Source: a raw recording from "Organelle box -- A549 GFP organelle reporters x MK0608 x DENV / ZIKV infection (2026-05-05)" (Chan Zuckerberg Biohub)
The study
Live A549 human lung adenocarcinoma cells carrying one GFP organelle marker and one mCherry virus reporter are filmed with or without dengue (DENV) or Zika virus, in MK-0608 (an inhibitor of viral genome replication) or its solvent DMSO.

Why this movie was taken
One of 16 fields of well D2, uninfected with DMSO, a vehicle control; the companion uninfected well D3 got 30 µM MK-0608. Fields may overlap and are not independent replicates. Top left, GFP-G3BP1 (a stress granule marker); top right, label-free phase, one plane; bottom left, mCherry pAL40 (DENV infection sensor); bottom right, merge, GFP green and mCherry magenta. From general knowledge, such sensors are anchored in the endoplasmic reticulum and enter the nucleus once cut by the viral protease. Spinning-disk confocal, 0.353 µm per pixel; four frames, at 0, 6, 12 and 18 h after the first. GFP is a maximum projection that may miss part of the cell depth. Fluorescence is reduced in size, gamma 0.7, fixed contrast, and can saturate; bleaching, drift and focus are uncorrected. Cells can move, divide or detach unseen between frames. Not chosen for its content; it may be uneventful.

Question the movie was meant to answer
Without virus or antiviral, how are G3BP1 and the sensor distributed, and do they, cell shape or cell coverage change over 18 h?

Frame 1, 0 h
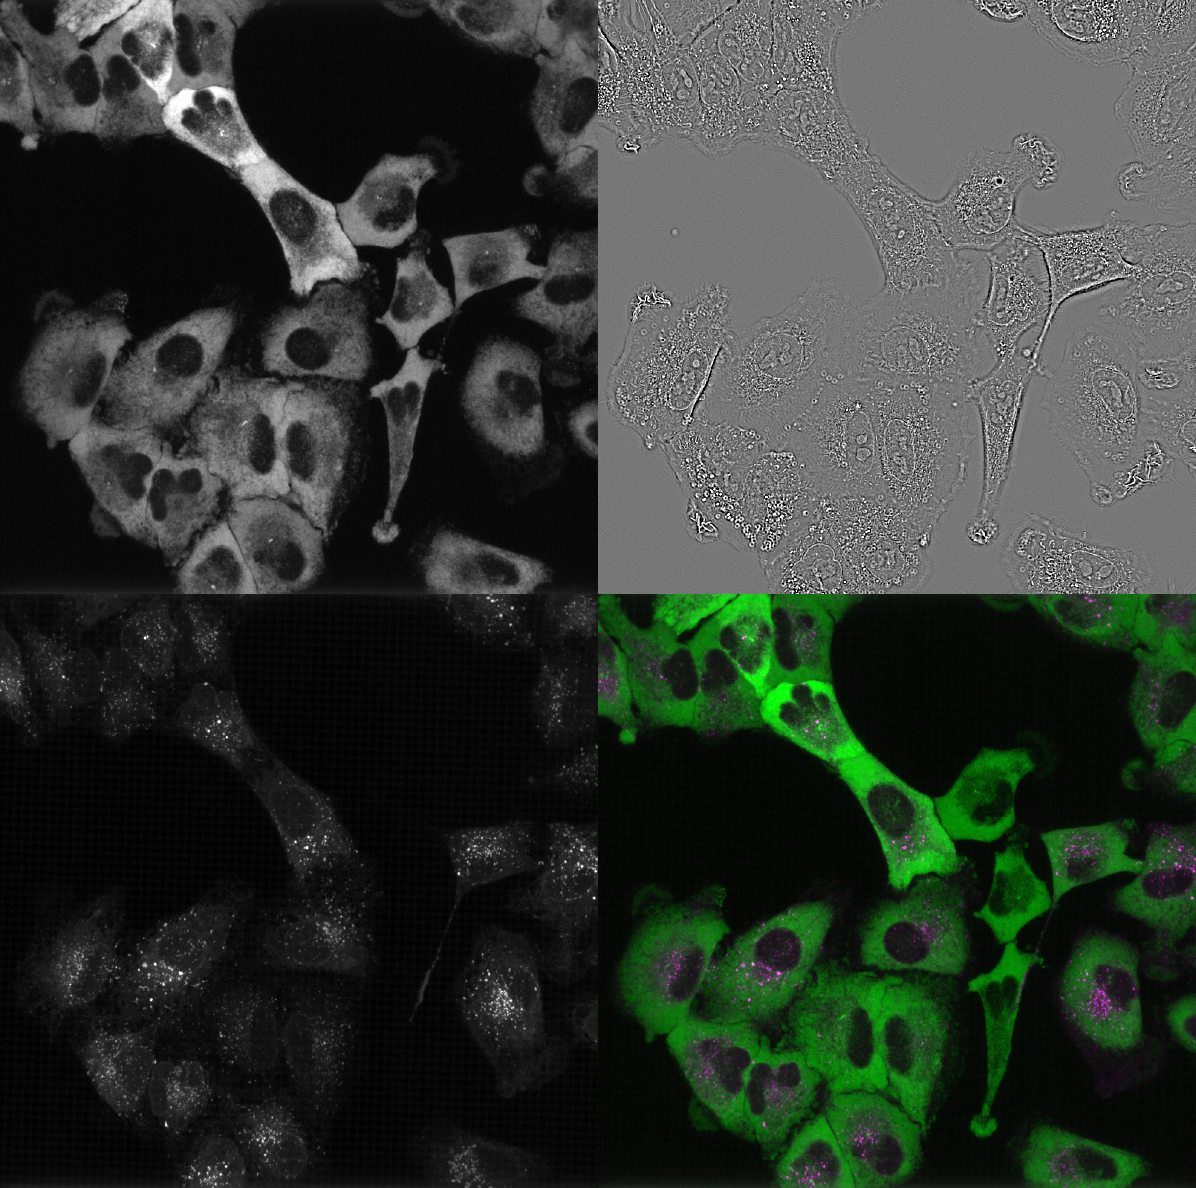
These A549 lung epithelial cells are in a resting state, with G3BP1 dispersed and the dengue sensor uncleaved as far as its location shows. G3BP1 is an RNA-binding protein that, in other work, condenses with stalled mRNAs into stress granules when translation initiation is blocked. Here it fills the cytoplasm smoothly and spares the nuclei. Many cells, including one with a lobed nucleus on the G3BP1-rich bridge between islands, hold just one or two tiny foci close to the nucleus, unlike the many scattered granules of that response. G3BP1 level varies severalfold between neighbours, probably through uneven reporter expression.

The sensor should stay anchored to ER membrane until a viral protease frees it to enter the nucleus. With no virus present, it is concentrated in juxtanuclear puncta over a faint haze. The haze continues across the nuclear areas but is usually no brighter there than beside them, so it probably includes ER above and below the nucleus. The puncta may be ER-derived clusters or mCherry that has persisted in lysosomes; no marker here tells which. A few cells, including the slender one trailing a tail, carry almost no sensor and could not report cleavage.

The cells form loose islands around open substrate, covering roughly 70% of it, some spread flat, others stretched, with ruffled margins suggesting motility. Several nuclei are deeply lobed, so irregular nuclear shape is present at baseline. The next 18 h test whether time, solvent and imaging alone disturb this state.

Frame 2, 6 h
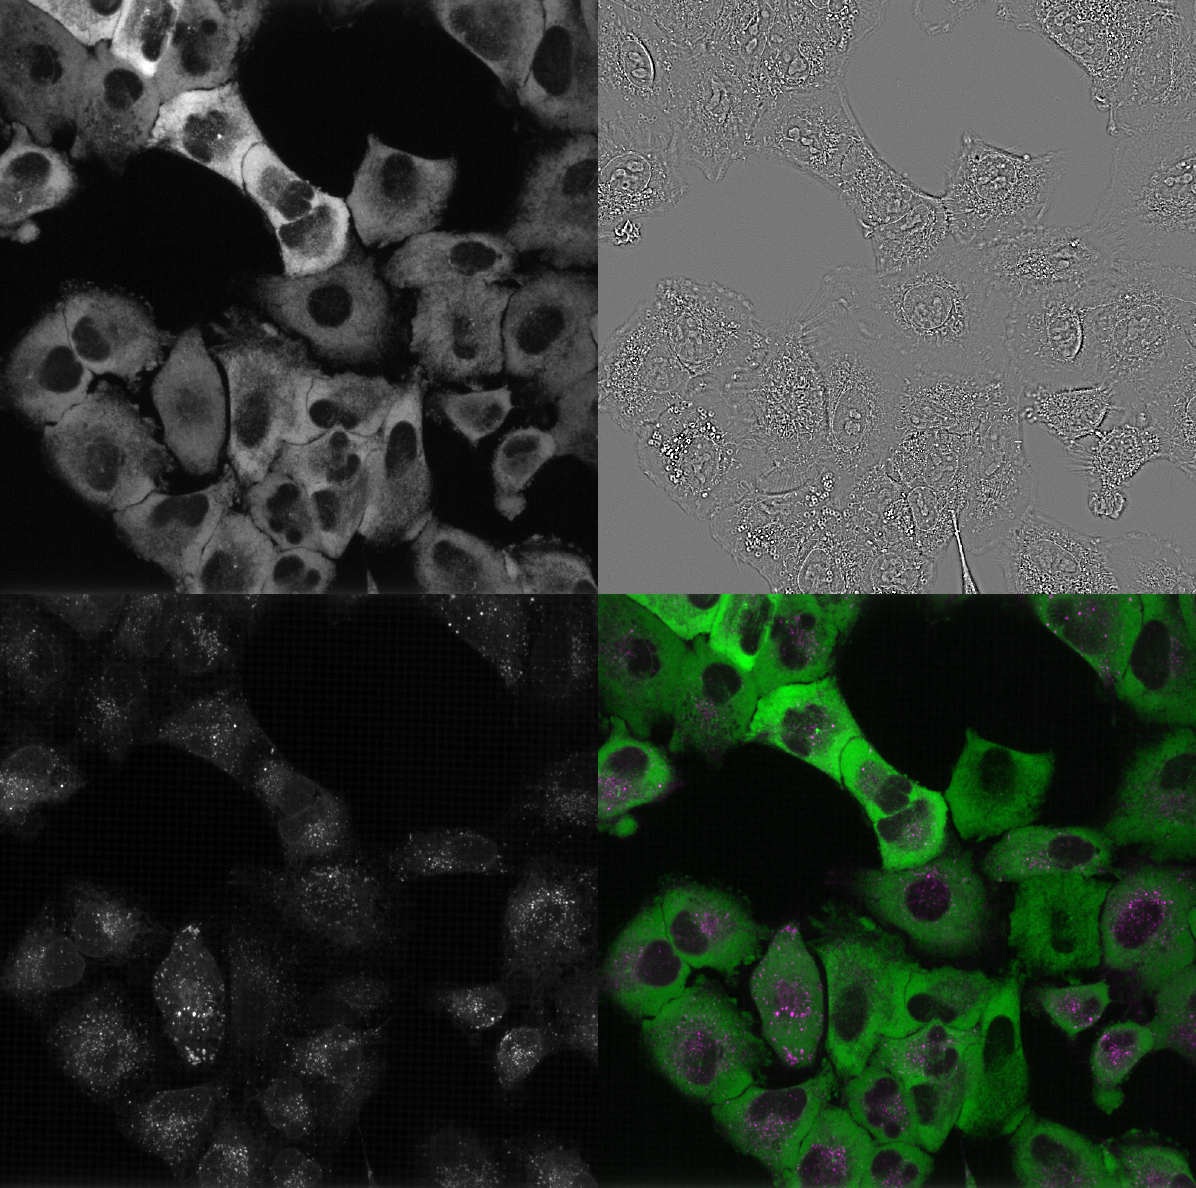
The cells keep moving and have probably divided, with no sign of stress or sensor cleavage. Where one G3BP1-rich cell bridged the gap, two similarly rich cells now abut across a sharp boundary, each with its own nucleus; they are most likely its daughters, though the division itself fell between frames. Likewise, where a broad sensor-rich cell lay flat, two compact sensor-rich cells now sit joined by a thin bridge, as cells recently out of mitosis often are. The field now holds about 35 cells against about 28 at 0 h. The lower island has rearranged and the slender cell has left its place, so not every cell can be matched.

One spindle-shaped, sensor-rich cell has drawn away from its neighbour, and G3BP1 spreads across it with only a slightly dimmer centre in place of the usual dark nucleus; phase shows no nuclear outline either. It may be entering mitosis, with its nuclear envelope open, but cytoplasm overlying the nucleus in projection could look the same.

Elsewhere G3BP1 stays smooth, and the isolated juxtanuclear foci, including the lobed-nucleus cell's, remain too few to suggest a stress granule response. Sensor puncta overlie some nuclei, but none fills evenly as released sensor should.

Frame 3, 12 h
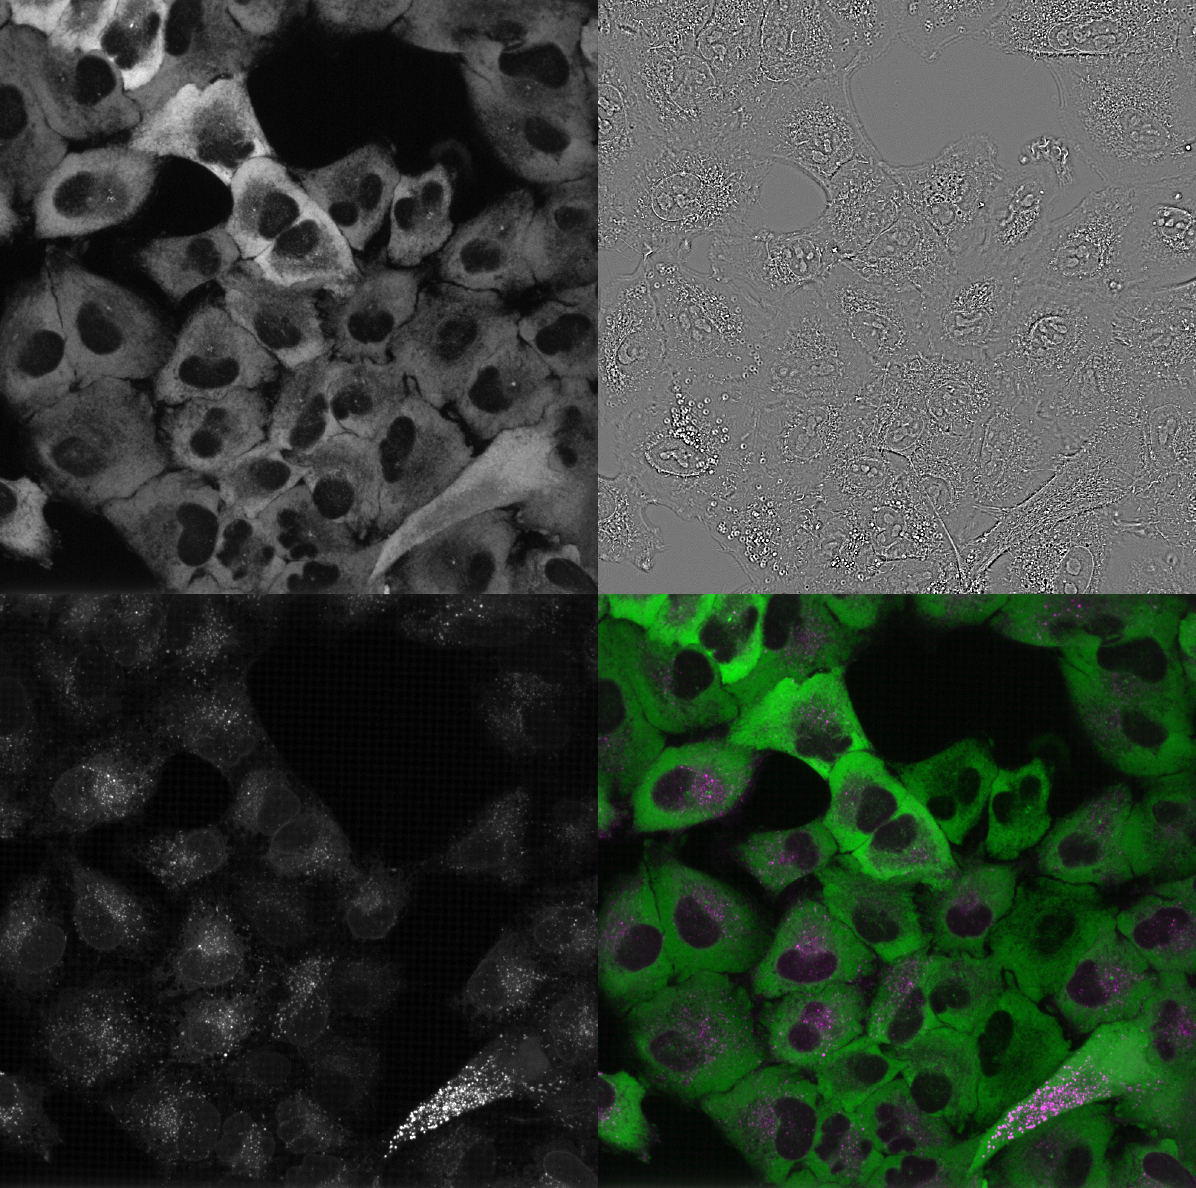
The cells are spreading and probably multiplying into the open substrate, still without a stress granule or sensor response. About 43 cells now cover over 90% of the field, up from about 35 on 80% at 6 h. The islands have merged, and one gap beside the G3BP1-rich bridge has narrowed to a small hole. The bridging pair remains joined, flatter than before.

Where the sensor-rich spindle cell stood, two neighbours now each have sensor puncta and a dark nucleus. They are probably its daughters, which would strengthen the mitosis reading. Likewise, two sensor-poor cells lie near the former position of one, as if low reporter content was inherited.

An elongated cell now overlies the lower island, perhaps the owner of the thin tail seen there earlier. Its coarse, bright sensor puncta pack the tapering half. A faint, smooth, nucleus-sized sensor patch lies at its broad end, but it is only about a fifth brighter than the cytoplasm beside it and G3BP1 does not dip there. ER-rich cytoplasm over the nucleus could look the same, so it is weak evidence of cleavage.

The lobed-nucleus cell's G3BP1 focus is no longer evident, while many other cells still carry one or two beside the nucleus, as they have since 0 h. Individual foci therefore seem to come and go without adding up to a response.

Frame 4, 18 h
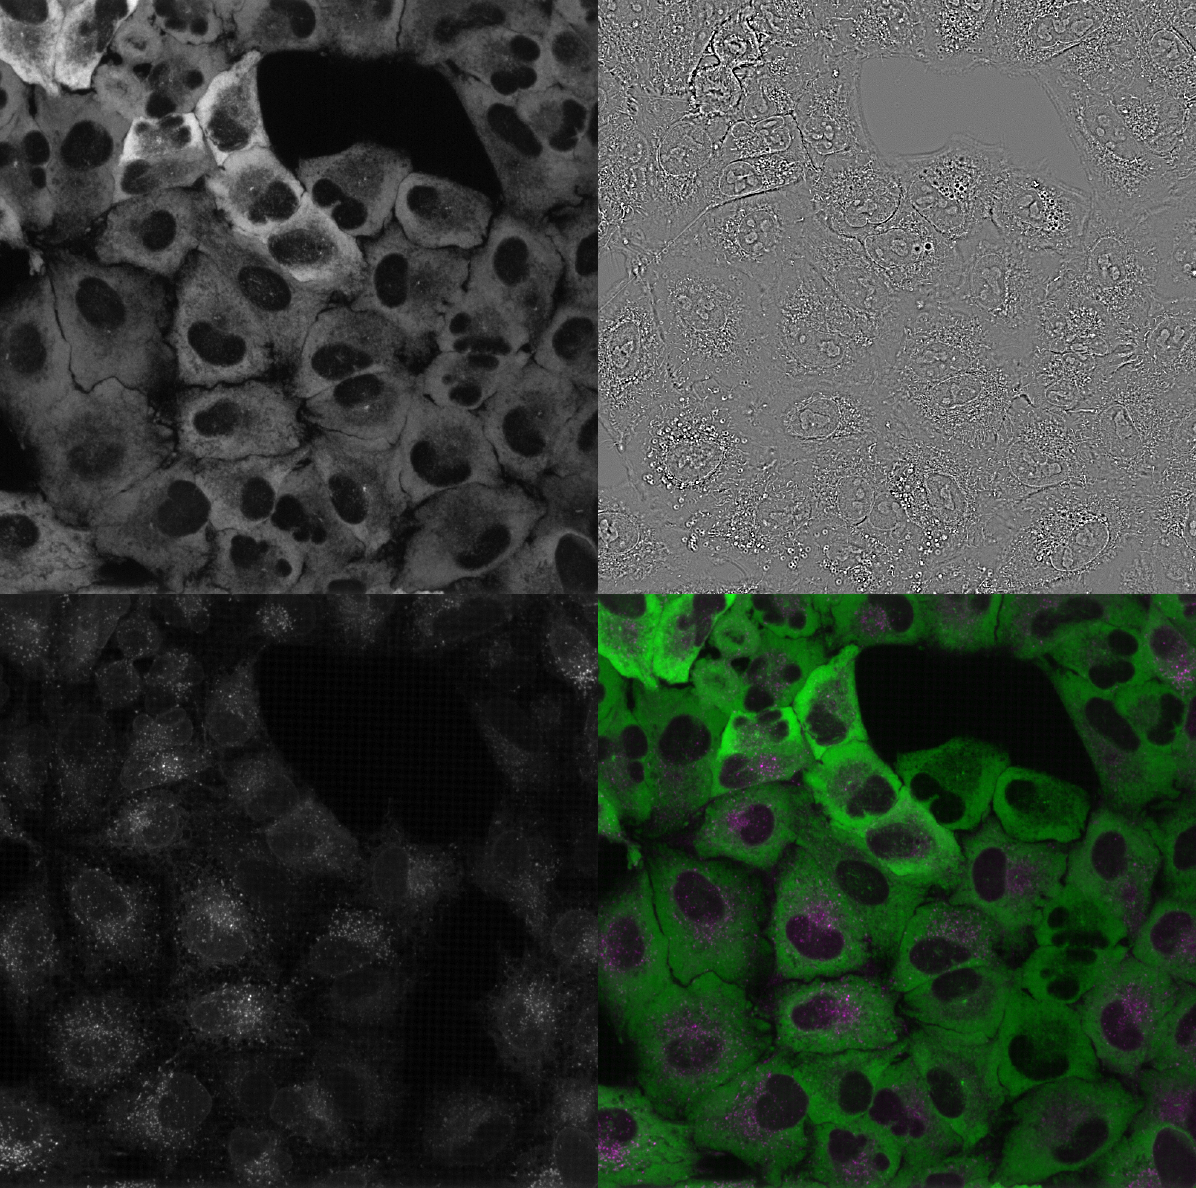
The cells are closing into a nearly continuous sheet, with resting G3BP1 and sensor patterns retained. The small hole beside the bridging pair has sealed, and the larger gap has shrunk as cells spread along its edges, including the sensor-poor pair.

Proliferation probably continues, with about 51 cells in view against about 43 at 12 h: two compact, rounded cells near the upper G3BP1-rich group may be newly divided daughters. Two sensor-poor cells in the lower sheet face each other with nuclei split into unequal lobes, where one sensor-poor cell with a single nucleus lay at 12 h. Faulty chromosome segregation could produce such a mirrored pair, but their division was not seen.

The elongated, sensor-packed cell is gone, having crawled off or detached, so its doubtful nuclear signal cannot be followed. Remaining cells keep juxtanuclear sensor puncta without filled nuclei. The brightest puncta have dimmed by almost half since 0 h while the haze has held steady, so the two sensor pools behave differently; turnover, dilution among daughters, bleaching or focus could contribute. G3BP1 shows only isolated foci. Dark droplets now stand out in gap-edge cells in phase, perhaps lipid or vacuoles, although focus affects their contrast. Thus, over 18 h, coverage and shape changed while neither reporter gave a clear response.

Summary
Uninfected A549 cells spread, moved and probably divided until they had nearly closed a sheet, with no clear reporter response. G3BP1 can condense into stress granules when translation initiation stalls. Here it stayed smooth in the cytoplasm and spared most nuclei, with only one or two tiny juxtanuclear foci in many cells from 0 h onward. The sensor should stay on ER membrane unless viral protease frees it. It kept a puncta-and-haze pattern; the brightest puncta dimmed by almost half over 18 h while the haze held steady.

At 0 h the cells formed loose islands. By 6 h two G3BP1-rich cells, probably daughters, stood in place of one, two compact sensor-rich cells joined by a thin bridge stood in place of another, and a spindle cell lacked a dark nucleus, perhaps in mitosis. By 12 h two cells occupied its place, the islands had merged, and a sensor-packed elongated cell overlay the sheet. By 18 h that cell was gone, one hole had sealed, and the main gap had shrunk. The field went from about 28 cells to about 51, a 1.8-fold rise that matches the 21 h cycle reported for A549 cells (PMC4964947). Proliferation alone could therefore supply the gain, although no division was caught directly and cells could also cross the field edge.

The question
The movie answers this partly. All four frames show diffuse cytoplasmic G3BP1 without widespread granules, and juxtanuclear sensor puncta without convincing nuclear filling. Nuclear areas carry a haze that is typically slightly weaker than that beside them. The one doubtful case is a smooth patch in the elongated cell at 12 h, which is only slightly brighter than its surroundings and could be ER-rich cytoplasm over the nucleus. Coverage rises from roughly 70% to 96%, less than the cell count, so the average cell occupies about a quarter less area and many cells become less stretched.

Six-hour gaps could hide brief granules, and sensor-poor cells could not report cleavage. Uncorrected bleaching prevents reading dimming as loss of protein. One control field cannot exclude effects of DMSO or imaging, and it says nothing about MK-0608 or virus.

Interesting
1. Several nuclei are deeply lobed from 0 h, and at 18 h two facing sensor-poor cells have unequally split nuclei where one cell with a single nucleus lay at 12 h. Faulty chromosome segregation could link them. The shapes are clear, but the cause is a guess. Imaging a DNA label every few minutes, with lamin staining, would test it.

2. The sensor forms puncta in most cells and also faintly outlines some nuclei, notably in the bridging pair at 12 h. The outline fits nuclear envelope and ER, while the puncta could be lysosomal mCherry, which is known to stay fluorescent there (PMC3931630). Puncta that dim while the haze holds support two pools, but not their identity, and dimming varied between other uninfected fields. ER and lysosome markers, plus blots for sensor fragments, would help.

3. Dark droplets in phase are prominent in the sensor-poor gap-edge cells at 18 h, and a likely forerunner of one held a single dark droplet at 0 h. Lipid could be accumulating, but focus and uncertain lineage make this tentative. A neutral-lipid dye with phase z-stacks and frequent tracking would test it.

